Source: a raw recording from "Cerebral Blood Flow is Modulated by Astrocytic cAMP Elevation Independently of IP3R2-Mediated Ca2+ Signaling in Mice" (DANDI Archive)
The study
The authors express bPAC, a bacterial enzyme that makes cAMP under blue light, in mouse cortical astrocytes by AAV. They ask whether a rise in astrocyte cAMP changes blood-vessel diameter, and whether that needs calcium release through IP3R2. Control mice, IP3R2 knockouts, startle and whisker stimulation serve as comparisons.

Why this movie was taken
It is one of several recordings of blue-light pulses in awake IP3R2-knockout and wild-type mice, not chosen for what it shows. Here: an awake male knockout, 15 weeks, somatosensory cortex from above, one-photon macroscope. Left: fluorescence of Pink Flamindo in astrocytes (brighter when cAMP rises); vessels are dark, single cells are not resolved. Right: smoothed change from the first 18 s (mid-grey none, white brighter, black dimmer; -12% to +12%). Blue light is on from 18.9 to 19.9 s; the even flash then is light leaking into the camera. The clip runs 0 to 119.2 s, 150 frames about 0.8 s apart, each averaging 4 raw frames; it is an excerpt of a longer recording. Blood volume, movement and bleaching also change brightness; motion and bleaching are not corrected. Scale not recorded; the view may be rotated or mirrored.

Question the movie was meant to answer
In a mouse lacking IP3R2, does brightness over the cortex or its vessels change after the blue-light pulse, and if so where, when and in which direction?

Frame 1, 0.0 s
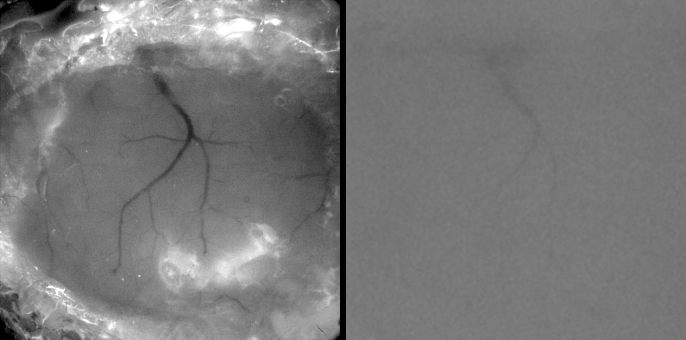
Astrocytes in this patch of somatosensory cortex are at rest, before any blue light. Their pooled Pink Flamindo signal reports cAMP as a diffuse glow between the vessels. Branching surface vessels stand out dark because blood carries no sensor and haemoglobin absorbs light; whether the central tree is arterial or venous cannot be told from shape alone. The intense patch near the ends of its branches could be strong expression or autofluorescent tissue, so brightness there need not mean high cAMP.

Astrocyte endfeet wrap the vessels that penetrate the cortex, where ions and lipid messengers they release can act on smooth muscle and pericytes. In astrocytes generally, Gq-coupled receptors release stored calcium through IP3R2, while Gs-coupled receptors, such as beta-adrenergic ones, raise cAMP. This knockout lacks IP3R2, so bPAC will test whether cAMP can influence vessels without that calcium route.

The parenchyma sits nearly 1% below its own 18 s average, and the central trunk and the start of its main branches are darker still. The cortex probably holds slightly more blood at this moment, most visibly in these vessels, as spontaneous vascular fluctuations in an awake mouse would produce, though a small brain shift could contribute.

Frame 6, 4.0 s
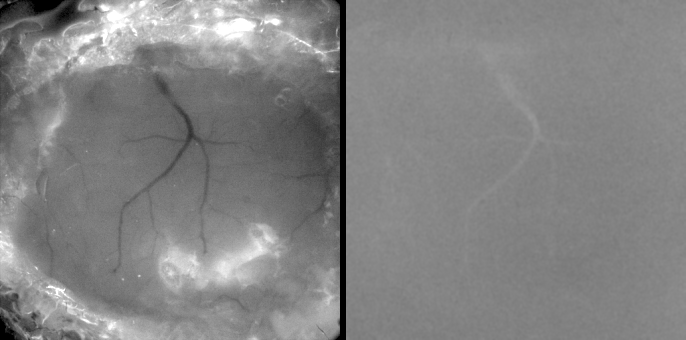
The vessel tree has swung from holding slightly more light-absorbing blood than its 18 s average to slightly less, well before any blue light. It stays faintly dark until about 1.6 s, matches its average at 2.4 s, and is brighter by 4.0 s along the trunk, main branches and finer side branches. The trunk shows the change first, but it is also the thickest part, so this need not mean a wave spreading outward.

Branches running in different directions brighten together without paired light and dark edges, which makes the sideways shift raised earlier less likely; a focus change could still contribute. The vessels are probably narrowing or carrying less haemoglobin, as in the slow spontaneous vasomotion and arousal-linked changes known in awake mice.

The tissue between vessels also brightens very slightly. Reduced blood absorption could explain this without a rise in astrocyte cAMP. Any response to bPAC must therefore stand out from this resting fluctuation.

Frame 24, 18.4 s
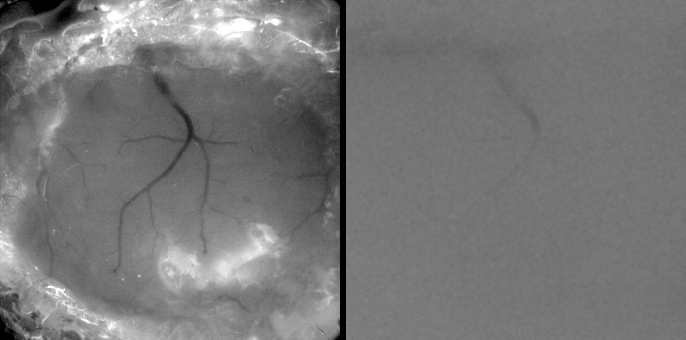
The vessel tree keeps swinging in blood content and goes into the blue-light pulse on its blood-rich side. It returns to its average by 6.4-8.8 s, turns pale again at 13.6 s along the trunk and branches, then by 16.0 s has reversed to darker than average and is still so at 18.4 s. Two pale phases about 10 s apart fit the roughly 0.1 Hz vasomotion known in awake mice, in which arteriolar smooth muscle rhythmically contracts and relaxes, though arousal or small movements could also produce them. Since this mouse lacks IP3R2, such swings do not need calcium release through it.

The parenchyma and a band at the window margin near the trunk follow the same course, ending slightly dim. Steady bleaching cannot explain the brightening at 13.6 s. More blood absorption is the simplest reading, but a small fall in cAMP is not excluded. A rebound toward average after the pulse could therefore mimic a brightening response.

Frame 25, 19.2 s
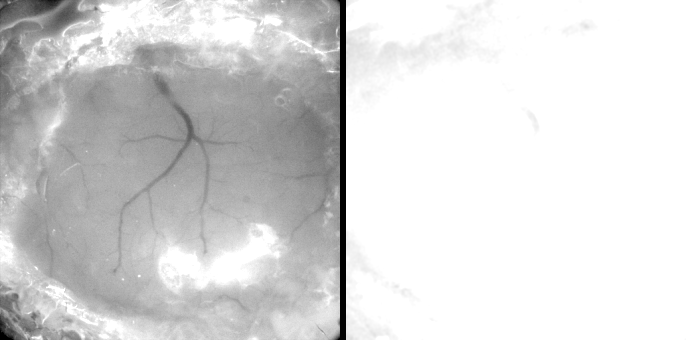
Blue light is now reaching the cortex, and bPAC in any astrocytes expressing it should be starting to convert ATP into cAMP. This step cannot be seen here: the whole field, including vessels and window margin, jumps together within one frame and exceeds the +12% display limit almost everywhere, as expected from leaked light and not from Pink Flamindo.

The curved stretch of trunk that was blood-rich at 18.4 s brightens least. Haemoglobin absorbs blue light strongly and this segment was already darker than its average, so its lag probably reflects blood absorption and is not evidence that the vessel has dilated. The vessel tree keeps its layout, with no obvious change in calibre.

In other work, bPAC's lit state outlasts the light by seconds to tens of seconds, so cAMP could keep accumulating after the pulse. Any sensor or vascular response must be judged once the leak ends, against the earlier slow swings.

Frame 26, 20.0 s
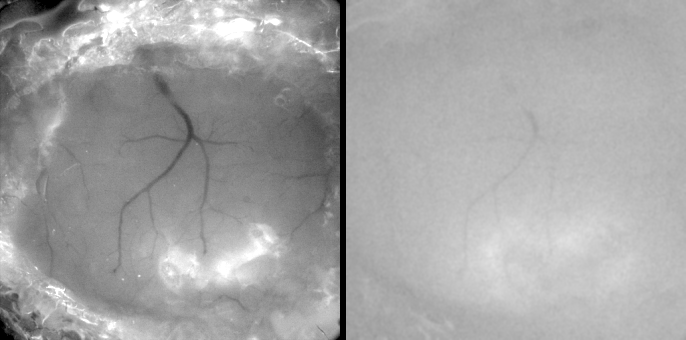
Any Pink Flamindo signal evoked by bPAC is only starting to become readable as the pulse ends. Most of the field has dropped below the +12% ceiling but stays several percent above baseline. Because vessels and window margin share this lift, most of it is probably pulse light still averaged into this frame, and not a cortex-wide rise in astrocyte cAMP.

The intense patch near the branch ends and the tissue around it stand out above that lift. An equal amount of added light would give a bright area a smaller percentage change, so something local is contributing. Astrocytes there may be making cAMP fastest, but stronger blue illumination, blue-excited autofluorescence or blue-light photoactivation of the sensor could look the same. Calcium sensors built on the same mApple protein brighten artificially in blue light (PMC13167472), although blue light alone barely raised Pink Flamindo in cultured cells (PMC5544736). Persistence and further growth would favour cAMP.

The trunk and branches lag the parenchyma, as at 18.4 s. Their earlier blood-rich state is enough to explain this, so no light-evoked dilation can be claimed yet.

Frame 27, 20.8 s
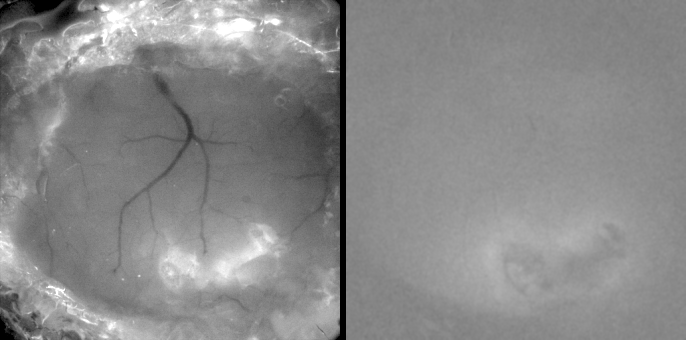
With the pulse over, astrocytes across the exposed cortex may be starting to raise cAMP through bPAC, most strongly around the intense patch. The halo of tissue there stays about 4% above baseline and cortex farther away 1-2%, while the window margin has fallen to about 0.5%. The halo is smaller than at 20.0 s because that frame still held pulse light, so whether cAMP is rising or falling cannot yet be read. Blue-light photoactivation of Pink Flamindo, which typically fades over seconds, could look the same.

The patch's core is up by nearly 3%, more than the distant cortex but less than its surround, so my earlier reading of the patch itself as a likely site of fastest cAMP production weakens. Its strong static glow probably dilutes any sensor change, as autofluorescence would; bleaching or slight movement could add to the uneven pattern.

The vessel tree has almost merged with the tissue around it, so its extra blood absorption has probably subsided. That fits the earlier slow swings; no light-evoked dilation is visible, and early constriction cannot be separated from them.

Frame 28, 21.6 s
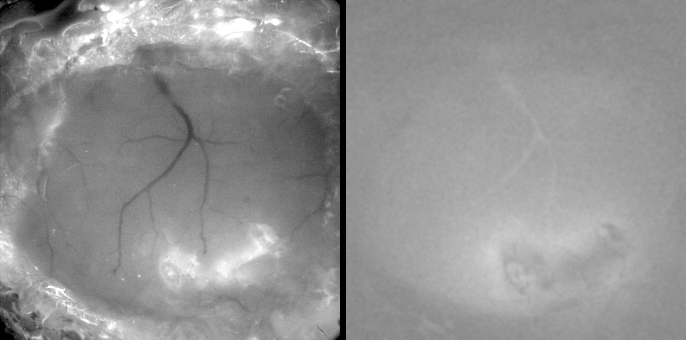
Astrocyte cAMP is probably climbing after the light has gone, across the cortex and fastest around the intense patch. The halo rises from about 4% to 6% above baseline and cortex away from it reaches 2.5-3.5%, while the window margin gains less than 1%. Reduced blood absorption, which brightened cortex and margin alike in earlier pale phases, can therefore supply only part of this. Fading photoactivation alone would not grow, so continuing cAMP production by bPAC in astrocytes becomes more plausible. The core still lags its surround, consistent with a static glow diluting any sensor change.

The vessel tree is briefly losing absorbing blood. The trunk, its fork and both main branches turn paler than the tissue beside them, by less than 1%; the rest of their brightening is shared with the glowing cortex around and beneath them. The vessels are probably narrowing slightly. This paling is no stronger than those at 4.0 and 13.6 s, which came about 10 s apart, so another was due around now and spontaneous vasomotion explains it without a bPAC-driven constriction.

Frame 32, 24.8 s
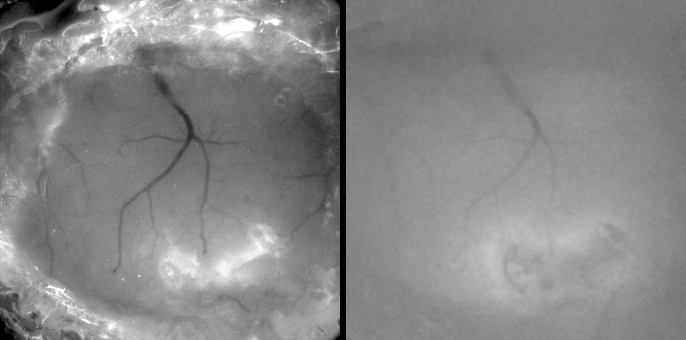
Astrocytes over much of the exposed cortex probably hold raised cAMP. The halo around the intense patch stays at 5-6% above baseline, after a peak near 22.4 s, and the wider parenchyma mostly at 1-2%, although vessels fill with blood and the window margin dims below its average. The halo's excess over distant cortex has grown since 20.8 s. Reduced blood absorption cannot sustain this. Persistent cAMP from bPAC fits better than photoactivation of Pink Flamindo that only fades after the flash, though slow photoactivation remains possible.

The vessels refill with absorbing blood instead of staying pale, so sustained constriction driven by bPAC looks unlikely. The pale tree blends into the tissue by 22.4 s, the trunk and one main branch turn darker than the cortex around them by 23.2 s, and the other branch and fine side branches join by 24.8 s. Since that cortex has brightened, this is a relative darkening: the trunk is only just back to its own baseline and the long branch is still above it. Smooth muscle is probably relaxing, but the trunk is hardly darker against its surroundings, and no wider, than at 16.0-18.4 s. Spontaneous vasomotion or arousal therefore explains the filling without astrocyte cAMP.

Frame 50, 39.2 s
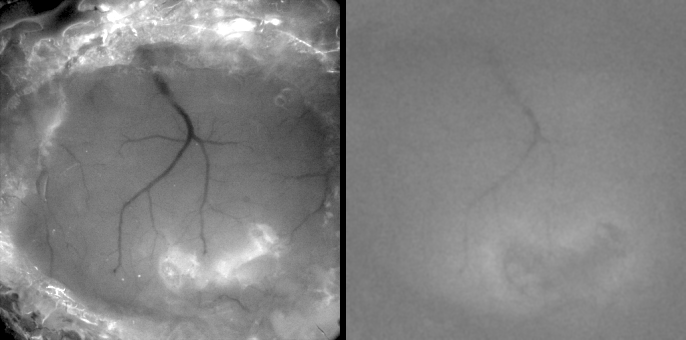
Astrocyte cAMP is probably declining from a plateau, with phosphodiesterases overtaking bPAC as the enzyme relaxes in the dark. The halo around the intense patch holds at 5-6% above baseline to about 33 s and the wider cortex mostly at 1-3%; both then fade together, to about 3% and under 1% by 39.2 s, some 19 s after the pulse. A plateau of roughly 10 s followed by a fall is less like photoactivation of Pink Flamindo fading straight from the flash, though that is not excluded. The dimming of the last frame is partly shared by the margin, so added blood absorption exaggerates it.

The vessel tree mostly remains darker than the cortex beside it but keeps fluctuating: it weakens at 28.0 s, darkens at 29.6 s, almost blends into the tissue at 32.0 s, is dark again at 33.6-35.2 s, weakens at 37.6 s and returns by 39.2 s. A pale phase like those at 4.0, 13.6 and 21.6 s is not evident. The darkening grows no deeper than before the pulse by any clear margin, and brighter surrounding tissue exaggerates vessel contrast, so vasomotion or arousal remains sufficient and a mild evoked dilation is not separable.

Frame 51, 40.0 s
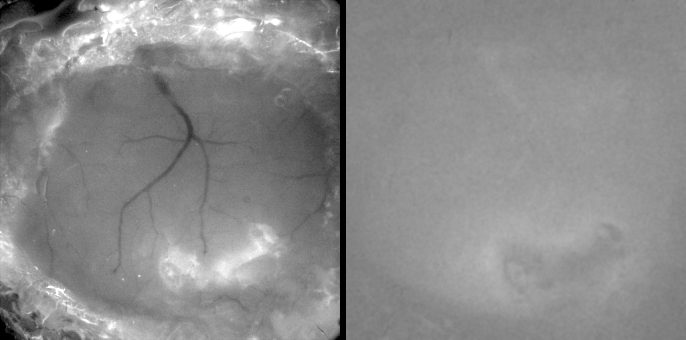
The vessel tree abruptly gives up its extra absorbing blood, interrupting the blood-rich bias that had fluctuated since about 23 s. Within one frame the trunk, fork and long branch go from darker than the cortex to matching it, and the upper trunk is faintly pale. The trunk's dark profile also becomes about 5% narrower and shallower, as constriction would make it; defocus would widen it. The vessels are probably constricting, as in the one-frame paling at 21.6 s, possibly with arousal. This comes some 20 s after the pulse with no new stimulus, so a spontaneous event explains it more easily than bPAC.

The parenchyma and window margin brighten by 1-2% too, as they did in the pale phases before the light, so less blood absorption across the field is the simplest reading. The sharper edges on the patch's rim allow a small focus change, but a sideways brain shift is not evident. The halo lifts with everything else, so this is not evidence of renewed astrocyte cAMP production; it and the wider cortex still exceed the margin, though by less than at 30 s.

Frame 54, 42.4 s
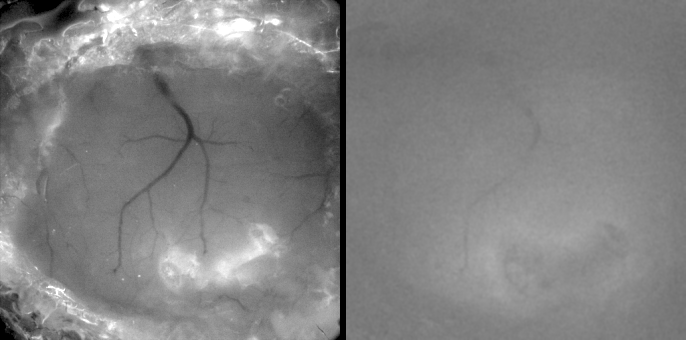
The vessel tree refills with absorbing blood after only a brief paling. The trunk blends into the tissue at 40.8 s, its curved stretch begins to darken at 41.6 s, and by 42.4 s the long branch is dark too, while the shorter main branch is hardly distinguishable. The trunk's profile regains its width as it darkens, so smooth muscle is probably relaxing again after a short constriction, much as in the pale-to-dark reversals after 13.6 and 21.6 s. Spontaneous vasomotion or arousal explains this better than a pulse delivered over 20 s ago.

The parenchyma and window margin dim progressively alongside, as expected when blood absorption returns; the softening edges of the patch's rim leave room for a small focus change. The halo dims with the rest but remains about 3% above baseline, and the cortex between it and the trunk still stands above the margin, so lingering astrocyte cAMP is still possible, without a distinct new fall.

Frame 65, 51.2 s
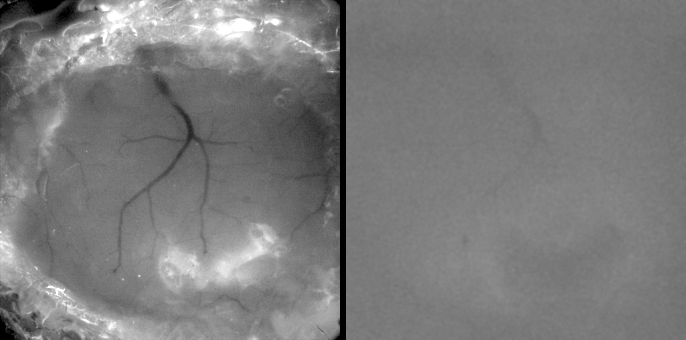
Astrocyte cAMP is probably returning to its resting level about 31 s after the pulse, as phosphodiesterases clear what bPAC made. The halo around the intense patch is still distinct at 44.0 s at about 3%, half its plateau, fades through 48.0-49.6 s and barely exceeds the surrounding cortex by 51.2 s; the wider cortex loses its smaller excess over the same period. The vessels are faint at both 46.4 and 51.2 s, yet the halo is much weaker at the later time, so added blood absorption in those vessels does not readily explain the fall. Decaying photoactivation of Pink Flamindo still could. The patch core now sits slightly below baseline, as does the whole field at this moment.

The vessel tree continues to fluctuate without settling into a sustained dilation. The trunk and both main branches darken by 45.6 s, weaken markedly at 46.4 s, darken again at 48.0-49.6 s, then fade. Reversals a few seconds apart still lie within the 0.05-0.25 Hz band described for vasomotion in awake mice, where it comes in irregular bursts (PMC12361817). These fluctuations do not track the halo's decline.

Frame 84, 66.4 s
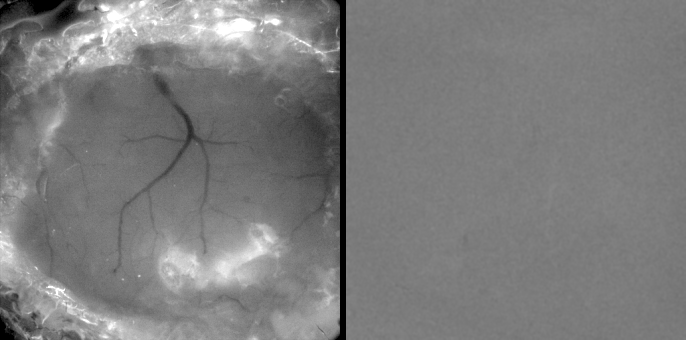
Astrocyte cAMP has probably returned to rest: the halo is barely visible by 56.0 s and gone by 61.6 s, about 40 s after the pulse, and the wider cortex has lost its excess over the window margin, leaving nearly uniform tissue. Phosphodiesterases clearing cAMP as bPAC relaxes would explain this, as would the end of Pink Flamindo photoactivation. The patch core, slightly dim at 51.2 s, recovers toward its surround by 56.0 s, which permanent bleaching would not do; blood absorption, focus or reversible sensor photophysics fits better.

The vessels keep fluctuating without a lasting change in blood content. The trunk and branches are blood-rich at 53.6 s, close to their surroundings at 56.0 s, and darken again at 57.6-59.2 s as strongly as before the pulse. The tree fades by 61.6 s, darkens along trunk and long branch at 63.2 s, turns faintly pale at 65.6 s and merges with the tissue by 66.4 s. Swings that continue undiminished with no halo left fit spontaneous vasomotion or arousal better than ongoing cAMP-driven dilation.

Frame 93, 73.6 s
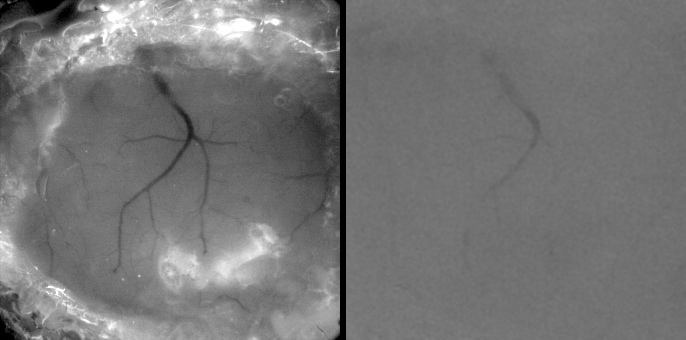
The vessel tree is refilling with absorbing blood about 54 s after the pulse, with no renewed halo to suggest that astrocyte cAMP is driving it. The trunk and long branch darken at 67.2-68.0 s, fade to baseline by 70.4 s, are barely visible at 71.2-72.0 s, then darken clearly by 73.6 s, most along the curved trunk and with a fine side branch joining; the shorter main branch hardly takes part. The trunk's profile is both wider and deeper at 73.6 s than at 71.2 s, so smooth muscle is probably relaxing and letting these vessels widen in another spontaneous or arousal-linked swing.

At 72.0 s the trunk carries thin paired edges and looks a little wider but shallower, which suggests a slight focus change in that frame. The broad darkening at 73.6 s fits added blood better. The parenchyma and window margin also dim at 73.6 s after being brighter at 70.4 s. Steady bleaching cannot explain that reversal; blood absorption or focus could, without any fall in cAMP.

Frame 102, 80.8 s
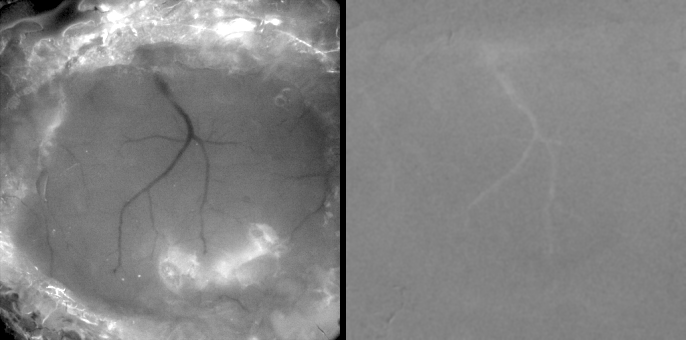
The vessel tree gives up its extra absorbing blood and swings to the blood-poor side, about 61 s after the pulse. The trunk stays dark through 76.8 s and the long branch has faded by 78.4 s; the tree then reverses within about 1.6 s, is faintly pale at 80.0 s and clearly pale by 80.8 s along the trunk and both main branches. The shorter branch, which hardly joined the filling, takes part now. Smooth muscle is probably constricting, perhaps with arousal, since noradrenaline constricts cortical arterioles in other work. Such a widespread paling without new light makes the one at 21.6 s weaker evidence for bPAC-driven constriction.

The parenchyma and window margin switch from dim to bright together, so less blood absorption or a small movement, hinted at by fine paired marks near the margin, explains this better than cAMP. Noradrenaline could also raise astrocyte cAMP, but the tissue around the intense patch brightens least, so the earlier halo has not returned.

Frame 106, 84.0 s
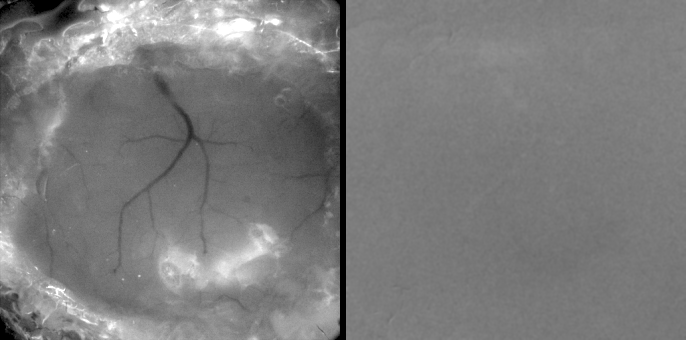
The vessel tree regains its lost blood within about 1.6 s and then settles near its baseline, so the constriction was brief. The trunk and both main branches are only faintly pale by 81.6 s and almost merge with the tissue by 82.4 s. A trace of paleness at 83.2 s is too weak to count as another swing, and by 84.0 s little remains beyond the upper trunk. Smooth muscle is probably relaxing back to its resting tone. Unlike the reversals after 13.6 and 21.6 s, this one has not yet run on into a blood-rich phase, which suits a short arousal-linked event or small movement at least as well as regular vasomotion.

The parenchyma loses its brightening alongside, as expected if blood absorption or focus had caused it. Tissue around the intense patch ends slightly dimmer than the rest, so the halo has not returned. Local bleaching, blood or focus could explain this; a fall in astrocyte cAMP below rest is possible but unsupported.

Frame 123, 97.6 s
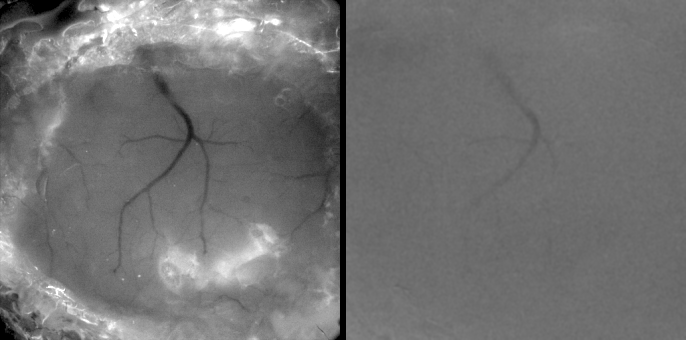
The vessel tree gives up blood once more before refilling and, this time, staying full. At 84.8 s the trunk and both main branches turn pale again, so the constriction at 80.8 s had a second, weaker phase. The trunk and long branch then darken by 86.4 s, about 66 s after the pulse, are clearly dark by 87.2-88.8 s and remain so to 97.6 s, with a fine side branch joining and only the start of the shorter branch taking part. The trunk's profile is about 5% wider than in its pale phases, so relaxed smooth muscle is probably holding these vessels open; if they are veins, blood could be pooling passively.

No halo has returned, so renewed bPAC-driven cAMP is an unlikely cause. A steady blood-rich phase this late, as dark and as wide as the one after 23 s, also weakens the case that the earlier one was an evoked dilation.

The parenchyma dims by about 1-2% by 88.8 s and stays dim, including a diffuse area near the window margin beside the trunk. Added blood absorption, bleaching or focus could explain this without a fall in cAMP.

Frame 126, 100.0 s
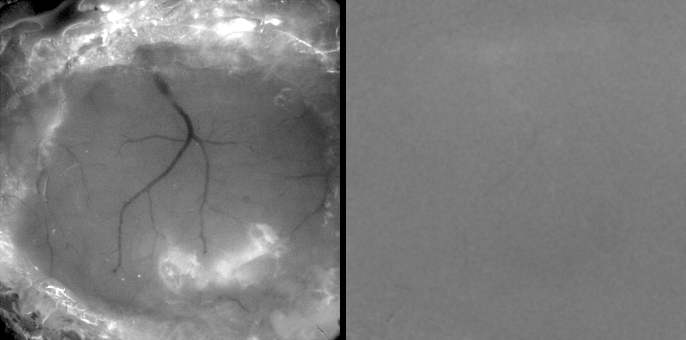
The vessel tree now gives up the extra absorbing blood it had held for roughly 12 s, so this blood-rich phase was long but not lasting. The upper trunk, long branch and fine side branch weaken by 98.4 s, the curved trunk stays faintly dark through 99.2 s, and by 100.0 s the tree almost merges with the tissue without turning clearly pale. If these are arterioles, smooth muscle is probably regaining tone; if veins, pooled blood is draining. Either can happen spontaneously or with arousal, and 80 s after the pulse bPAC is an unlikely trigger.

The parenchyma brightens alongside, most in the last step, and the diffuse dim area near the window margin beside the trunk disappears. Bleaching, which I had listed for that dimness, would not reverse, so blood absorption or focus fits better. The margin brightens in the same step, but it has done so with every paling of the tree, and the brain does not visibly shift, so movement is not needed. Tissue around the intense patch stays slightly dimmer than the rest, giving no sign of renewed astrocyte cAMP.

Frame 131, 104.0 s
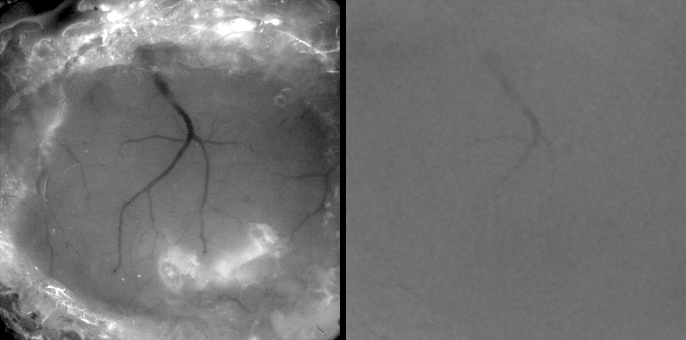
The vessel tree refills with absorbing blood about 83 s after the pulse, so the draining at 100.0 s was only a short interruption, like the one at 40.0 s. It matches its baseline through 101.6 s, then the curved trunk faintly darkens at 102.4 s. The upper trunk and long branch follow by 103.2 s, and by 104.0 s the trunk is darker still, with a fine side branch and the start of the shorter branch joining while the long branch eases slightly. If these are arterioles, smooth muscle is probably relaxing again; if veins, they are refilling passively. A swing this late, with no halo, points to spontaneous or arousal-linked tone and not to bPAC.

The parenchyma and window margin start dimming by 100.8-101.6 s, before the tree darkens, and continue to 104.0 s. Blood in unresolved small vessels could rise first, but the margin's participation makes a slow focus change or settling after movement at least as likely. A cortex-wide fall in astrocyte cAMP is not needed.

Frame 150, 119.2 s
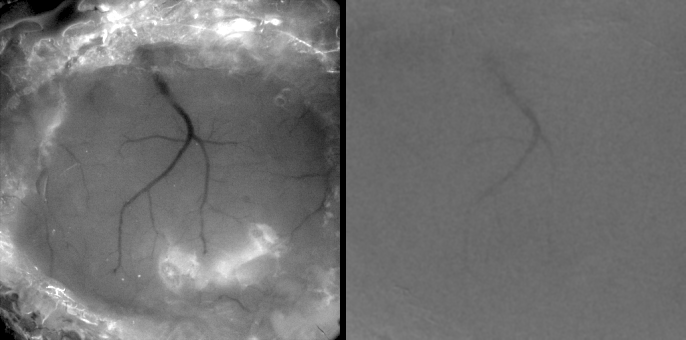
The vessel tree empties its extra absorbing blood once more, then refills slowly, ending about 99 s after the pulse in one of its more complete blood-rich states. The trunk is still dark at 106.4 s and the tree merges with the tissue at 108.8 s. Trunk and long branch return faintly by 112.0 s, nearly vanish at 113.6 s, strengthen from 115.2 s, and by 119.2 s the fine side branch and, weakly, the shorter branch have joined. If these are arterioles, smooth muscle is probably relaxing gradually; if veins, they are filling passively. With no halo, spontaneous or arousal-linked tone explains this better than bPAC.

The parenchyma brightens and dims in step, and the dim area near the margin returns, so blood absorption or focus explains these swings without a cAMP change. The whole field, margin included, ends about 2% below its starting average, as slow bleaching would also produce.

Across the clip, the clearest pulse-linked change is a brightening of the whole exposed cortex, 2-3% in most places and about 6% around the intense patch, that holds for some 10 s and fades within about 40 s, from cAMP or photoactivation. The vessels show no response separable from their ongoing swings, but one trial cannot exclude a small one.

